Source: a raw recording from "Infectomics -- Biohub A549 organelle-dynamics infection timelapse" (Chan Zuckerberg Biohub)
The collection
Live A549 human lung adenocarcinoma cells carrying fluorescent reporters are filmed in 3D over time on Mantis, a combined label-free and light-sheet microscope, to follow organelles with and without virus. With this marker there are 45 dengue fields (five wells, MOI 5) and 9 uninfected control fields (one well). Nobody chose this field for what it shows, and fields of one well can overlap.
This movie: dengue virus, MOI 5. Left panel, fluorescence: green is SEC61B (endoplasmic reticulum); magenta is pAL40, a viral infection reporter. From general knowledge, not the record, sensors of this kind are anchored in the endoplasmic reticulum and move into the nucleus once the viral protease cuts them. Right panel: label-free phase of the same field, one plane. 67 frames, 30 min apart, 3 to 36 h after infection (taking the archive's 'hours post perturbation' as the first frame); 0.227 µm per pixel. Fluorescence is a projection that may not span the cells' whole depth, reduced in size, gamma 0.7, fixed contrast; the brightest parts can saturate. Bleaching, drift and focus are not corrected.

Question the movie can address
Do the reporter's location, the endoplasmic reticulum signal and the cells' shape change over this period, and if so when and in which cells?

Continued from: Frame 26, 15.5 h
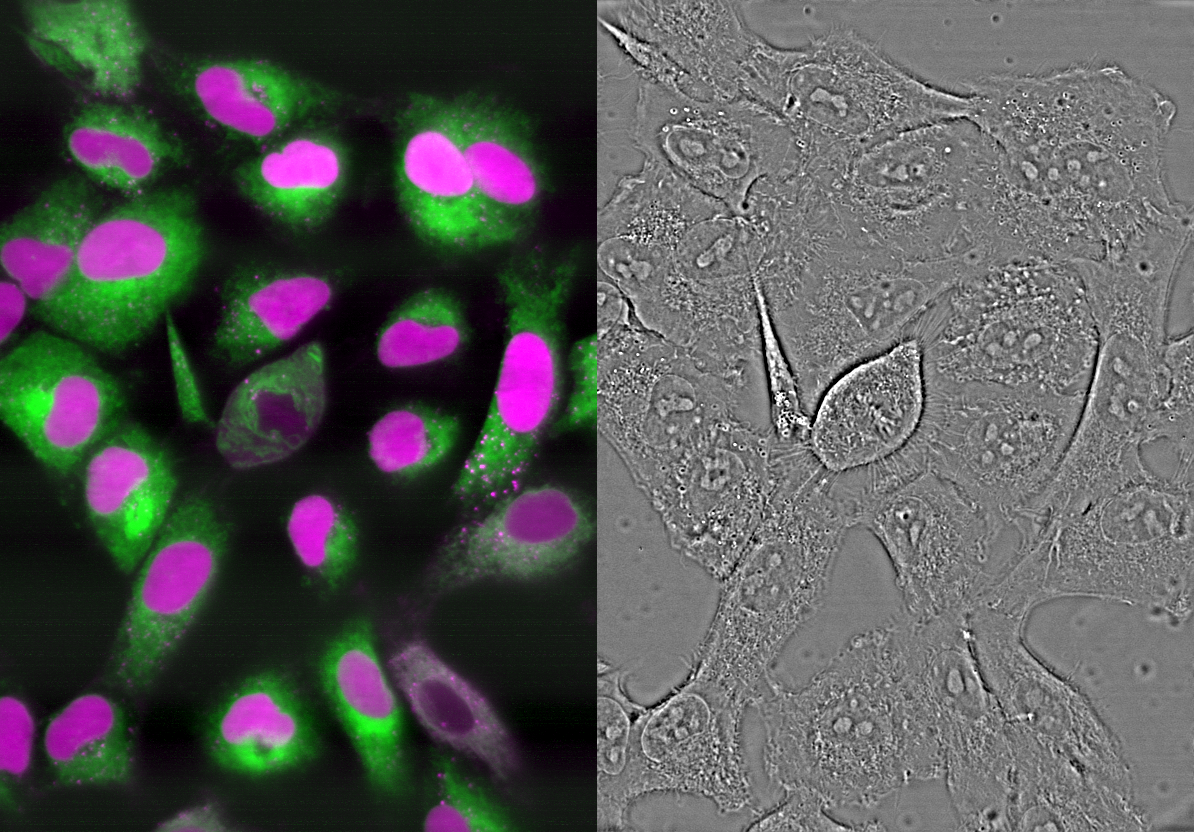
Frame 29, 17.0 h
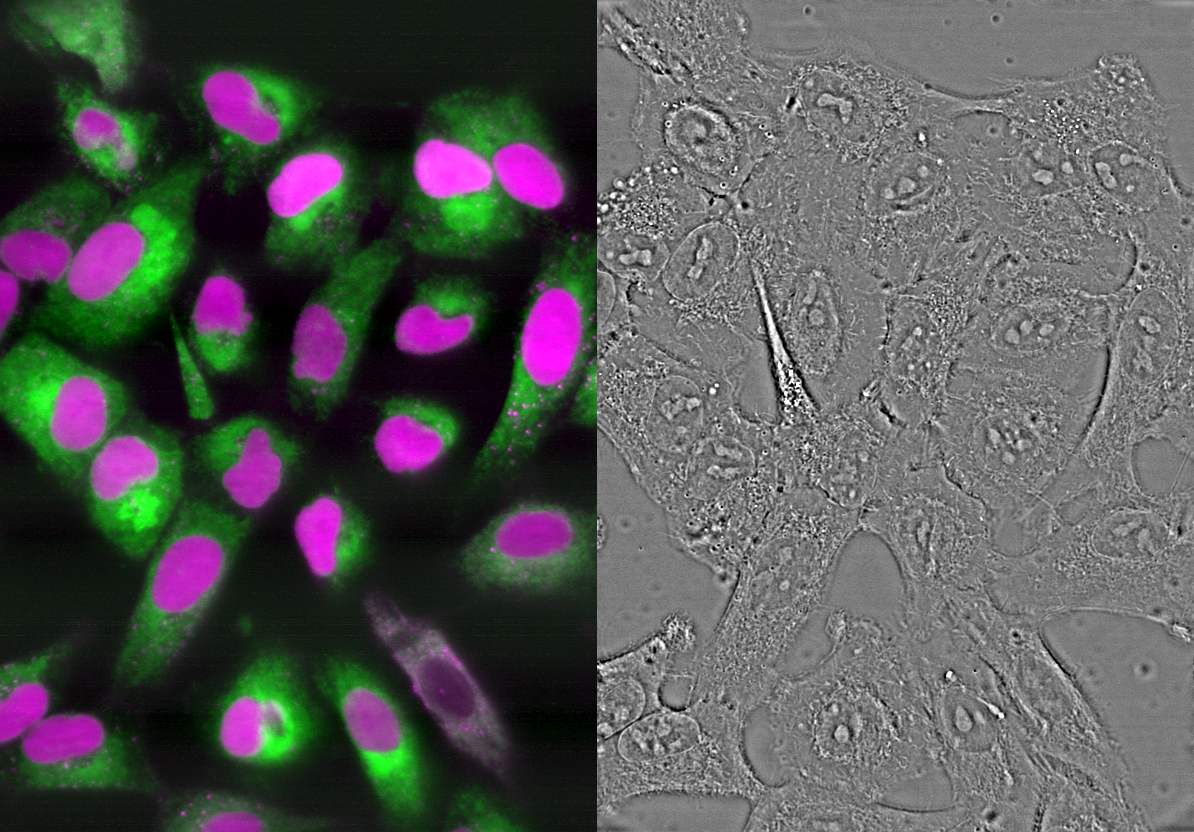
Dengue's protease activity continues to show in the undivided lower right cell nearest the right edge, where conversion began in the previous hour or so. Nuclear pAL40 rises at each step from 15.5 to 17.0 h while its cytoplasmic haze fades, until the nucleus holds nearly three times the cytoplasmic level. With little change in nuclear size, this favours release and import over compaction. Its elongated neighbour below keeps a dim nucleus within pAL40 haze, so the two cells are out of step.

The central cell has completed mitosis by 16.0 h. Its daughters regain nuclear pAL40 within half an hour and respread by 17.0 h, but stay dimmer than most neighbours, consistent with their mother's modest pool.

Dense SEC61B patches beside nuclei are becoming more common: the lower-left focus persists, the large upper-left cell gains one by 16.5 h, and ER in the bottom central cell packs into an indented nucleus. Flaviviruses, dengue included, gather ER into dense perinuclear replication compartments, for Zika from about 16 h [PMC10754076], so early viral remodelling is plausible, but cell rounding or ordinary ER stacking could contribute and SEC61B alone cannot tell them apart.

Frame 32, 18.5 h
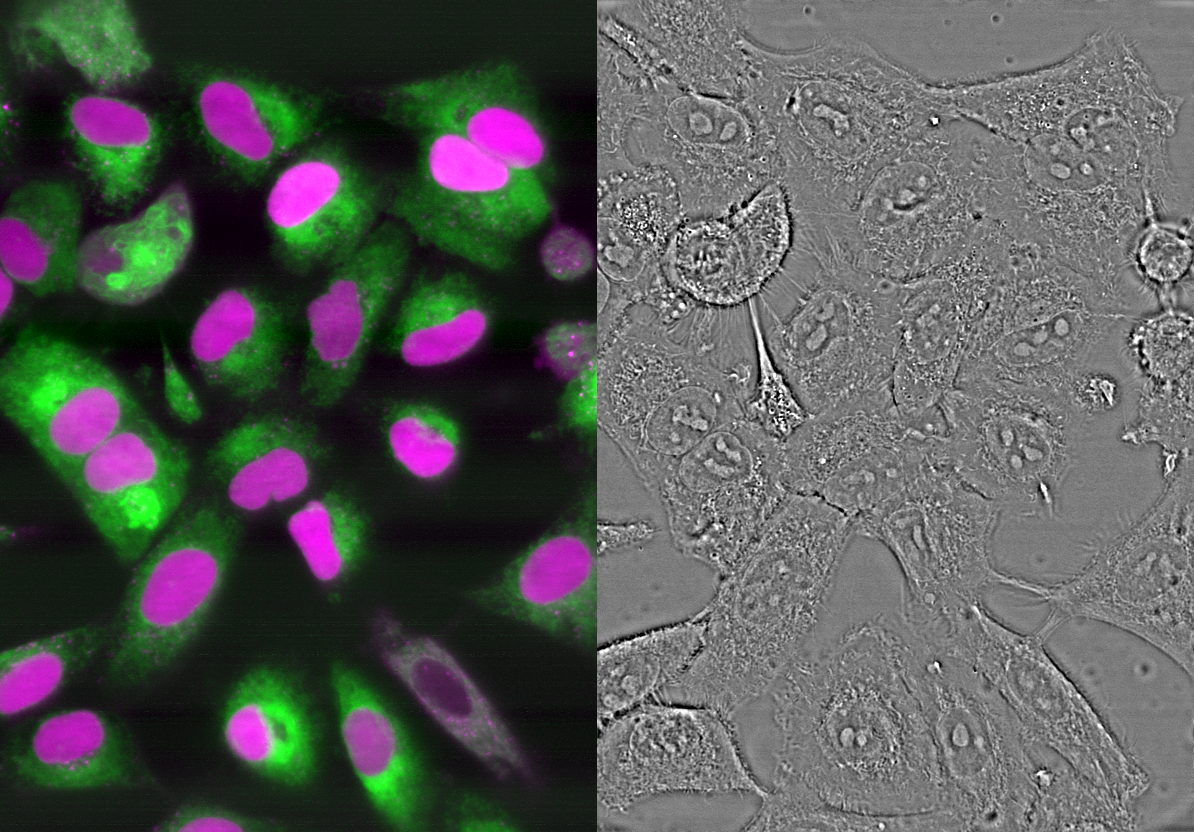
Nuclear pAL40 pools collapse in two strongly positive cells as they contract. In the SEC61B-bright upper-left cell, the nucleus is intact at 18.0 h; by 18.5 h the cell has rounded onto retraction fibres, pAL40 is spread through it, and SEC61B is clumped around darker areas. Mitotic envelope breakdown is the likeliest cause. The right-edge cell has dispersed its reporter by 18.0 h and is two small, round, linked bodies by 18.5 h, probably daughters. Early death with fragmentation would look similar, so both cells need to respread and refill nuclei to prove division.

The lower right cell near the edge keeps gaining nuclear pAL40 as its haze fades, supporting cleavage there. Its elongated neighbour remains unconverted.

The dense SEC61B patch in one upper-right cell spreads out by 18.5 h. At least some patches are therefore reversible ER stacking, which weakens their value as signs of viral remodelling, although the lower-left focus persists.

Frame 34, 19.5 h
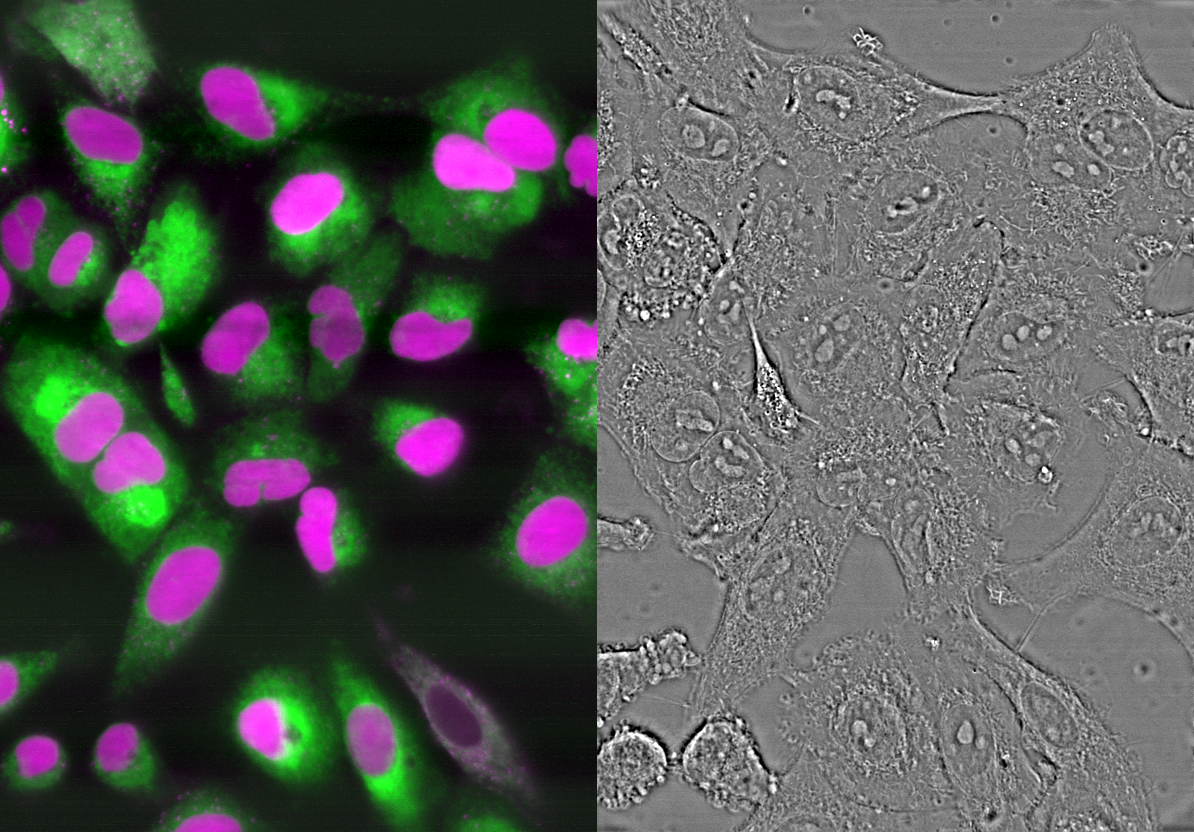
Both contracted cells from 18.5 h were dividing, not dying: their daughters rebuild nuclei and refill them with pAL40. The right-edge cell's daughters have bright nuclei by 19.0 to 19.5 h. The SEC61B-bright upper-left cell has split by 19.0 h, and its daughters' nuclei enlarge and brighten by 19.5 h. One daughter seems to keep most of the bright ER, while the smaller one, beside the left-edge cell, looks much dimmer; partition may be unequal, although overlap makes this uncertain.

A third reporter-positive cell, at the lower left, completes the same cycle within the hour. It is round with dispersed pAL40 and a SEC61B rim around an ER-free centre at 19.0 h, then two linked daughters with compact, refilled nuclei by 19.5 h. Strong nuclear reporter thus remains compatible with mitosis.

Two central interphase nuclei become more deeply lobed or notched, cause unclear. The elongated lower right cell stays unconverted, its nucleus dark within pAL40 haze, and the established dense SEC61B patches persist without spreading.

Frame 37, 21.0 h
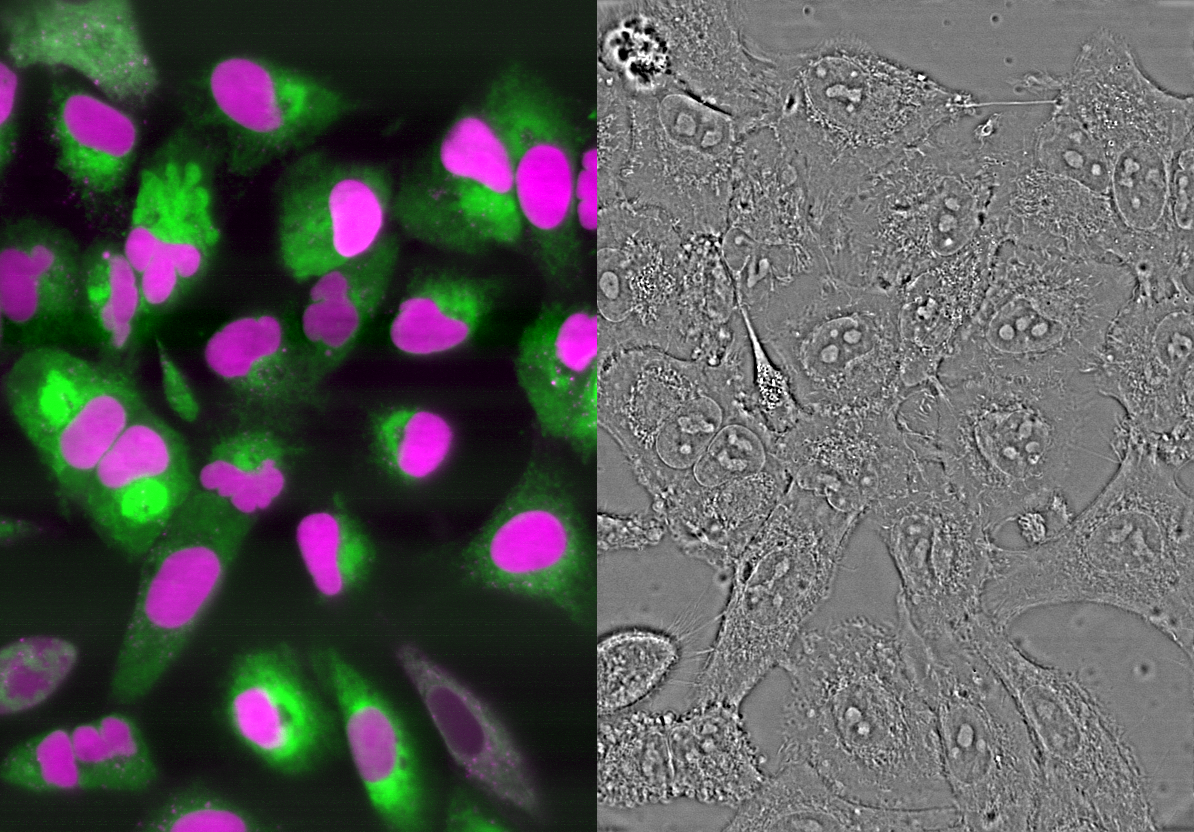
A first collapsed cell probably appears, while nuclei lose their smooth outlines in several reporter-positive cells and the cell cycle continues. In the top-left corner a granular body clumps at 20.5 h and is a coarsely blebbed cluster by 21.0 h. No pAL40-filled nucleus can be matched to it and a SEC61B-bright cell lies beneath, so neither its reporter state nor its origin is clear; a dying cell drifting in is possible.

The lower central nucleus folds into several lobes around a small SEC61B focus. In the SEC61B-bright upper-left daughter, the nucleus becomes multilobed as its ER splays into finger-like sheets, and one of the lower-left daughters' nuclei looks divided into lobes by 20.5 h. These nuclei still hold pAL40 and the cells stay spread, so they have not disintegrated, though that does not exclude later death. Crowding of ER and cytoskeleton into the nuclear indentation could bend the envelope, as could uneven post-mitotic reassembly; uninfected cells of this experiment also show some notched and lobed nuclei. Viral replication compartments are possible, but SEC61B cannot identify them.

A left-edge cell rounds onto retraction fibres by 21.0 h and its nuclear pAL40 disperses, probably mitosis. The upper-right SEC61B patch condenses again, reinforcing its reversibility. The smaller upper-left daughter shows bright ER beside its nucleus, so I probably overstated unequal partition. The elongated lower right cell remains unconverted.

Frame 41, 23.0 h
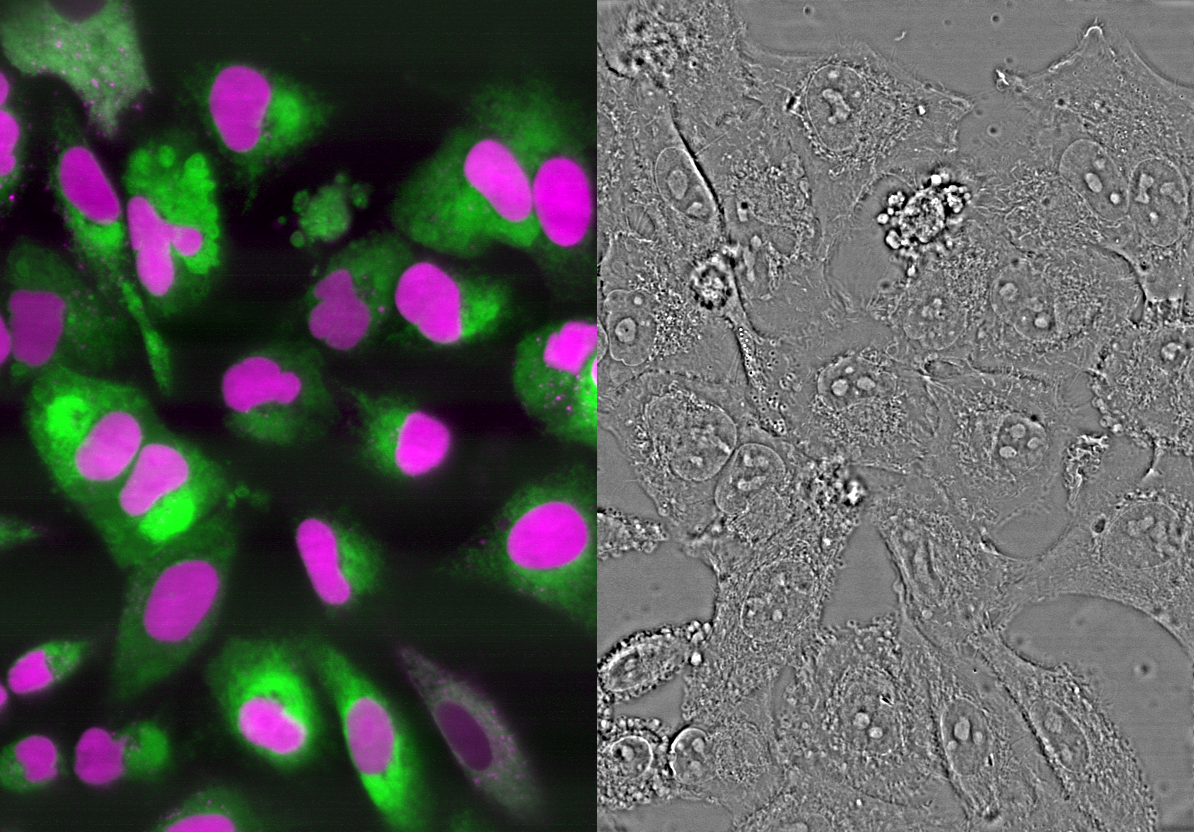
Cell death now appears clearly, probably apoptosis, with three reporter-positive cells lost in two hours. The lower central cell with the lobed nucleus breaks into a blebbed cluster by 21.5 h, splitting SEC61B and pAL40 into separate bodies. The smaller upper-left daughter collapses by 22.0 h, and an upper central cell with one of the brightest nuclei follows by 23.0 h. Each goes within about 30 min, and its nuclear pAL40 is fragmented or lost, probably through nuclear breakdown and leakage or degradation.

All three are daughters of cells that divided in view while already reporter-positive: the lower central cell about 5 h after its birth, the upper-left daughter about 3 h, the upper central cell about 12 h. Completing mitosis therefore does not protect a cell from later collapse. Lobing alone does not predict death: the large upper-left daughter survives, its ER fingers swelling into rounded knobs, while the upper central nucleus stayed smooth until collapse. Uninfected fields of this experiment show no such loss at these times, which makes viral stress the likelier cause, although most neighbours are also reporter-positive and survive.

The left-edge cell probably completed mitosis, with a pAL40-filled nucleus visible by 22.0 h. The elongated lower right cell remains unconverted.

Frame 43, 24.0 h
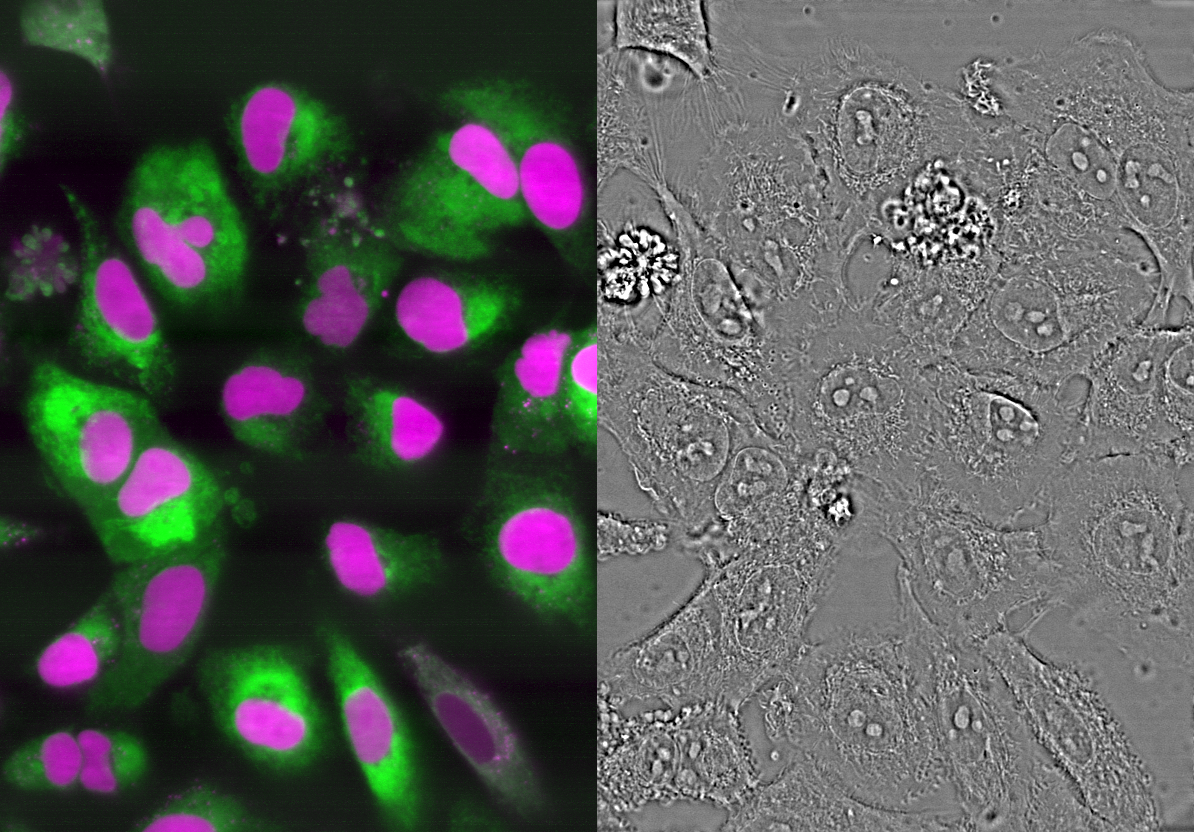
Another reporter-positive cell dies, again probably by apoptosis, although its nuclear pAL40 was only moderate. The left cell is spread with an intact, notched nucleus at 23.0 h; by 23.5 h it is a contracted rosette of SEC61B-containing blebs around faint, dispersed pAL40, and it has not respread by 24.0 h. With one of the dimmer positive nuclei now lost too, death is not simply following reporter brightness. The upper central corpse meanwhile breaks into scattered SEC61B-bearing bodies, as expected for late apoptotic disassembly.

The large upper-left daughter recovers a smoother ER: its SEC61B knobs merge into a broad sheet by 24.0 h while its nucleus stays lobed and pAL40-filled. That ER swelling is therefore reversible, though its reversal does not show that the cell is undamaged.

The elongated lower right cell's nucleus looks marginally brighter at 24.0 h but is still only about level with its pAL40 haze, so conversion is unproven. The top-left corner cell, rich in cytoplasmic pAL40, retracts onto fibres; migration, mitosis or early death all remain possible.

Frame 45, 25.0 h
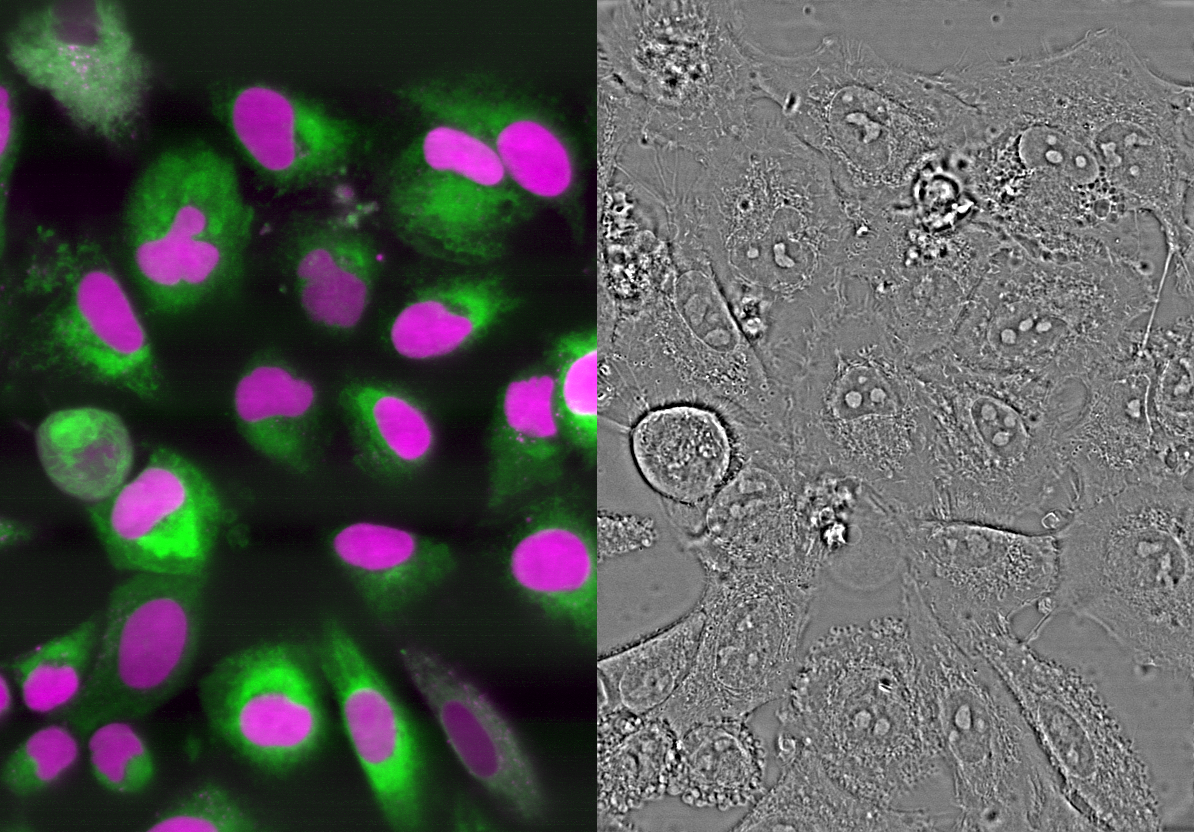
One more reporter-positive cell has probably entered mitosis, so death and division now run side by side. At the left, the upper of two adjoining SEC61B-bright cells is spread with an intact pAL40-filled nucleus at 24.5 h. By 25.0 h it is a smooth sphere with dispersed pAL40 and SEC61B gathered around a darker region. That fits envelope breakdown; its smooth edge contrasts with the blebbed rosette of the dying left cell, but division is not yet shown.

The left corpse loosens into SEC61B-bearing fragments with little pAL40, and the upper central corpse compacts.

The top-left corner cell was migrating: it spreads inward and reveals a dark nucleus within pAL40 haze, a second apparently unconverted cell. The elongated lower right cell's nucleus edges brighter again relative to its fading haze, which may be the start of cleavage but is still small. The established lobed nuclei stay pAL40-filled, and no new dense ER patch appears.

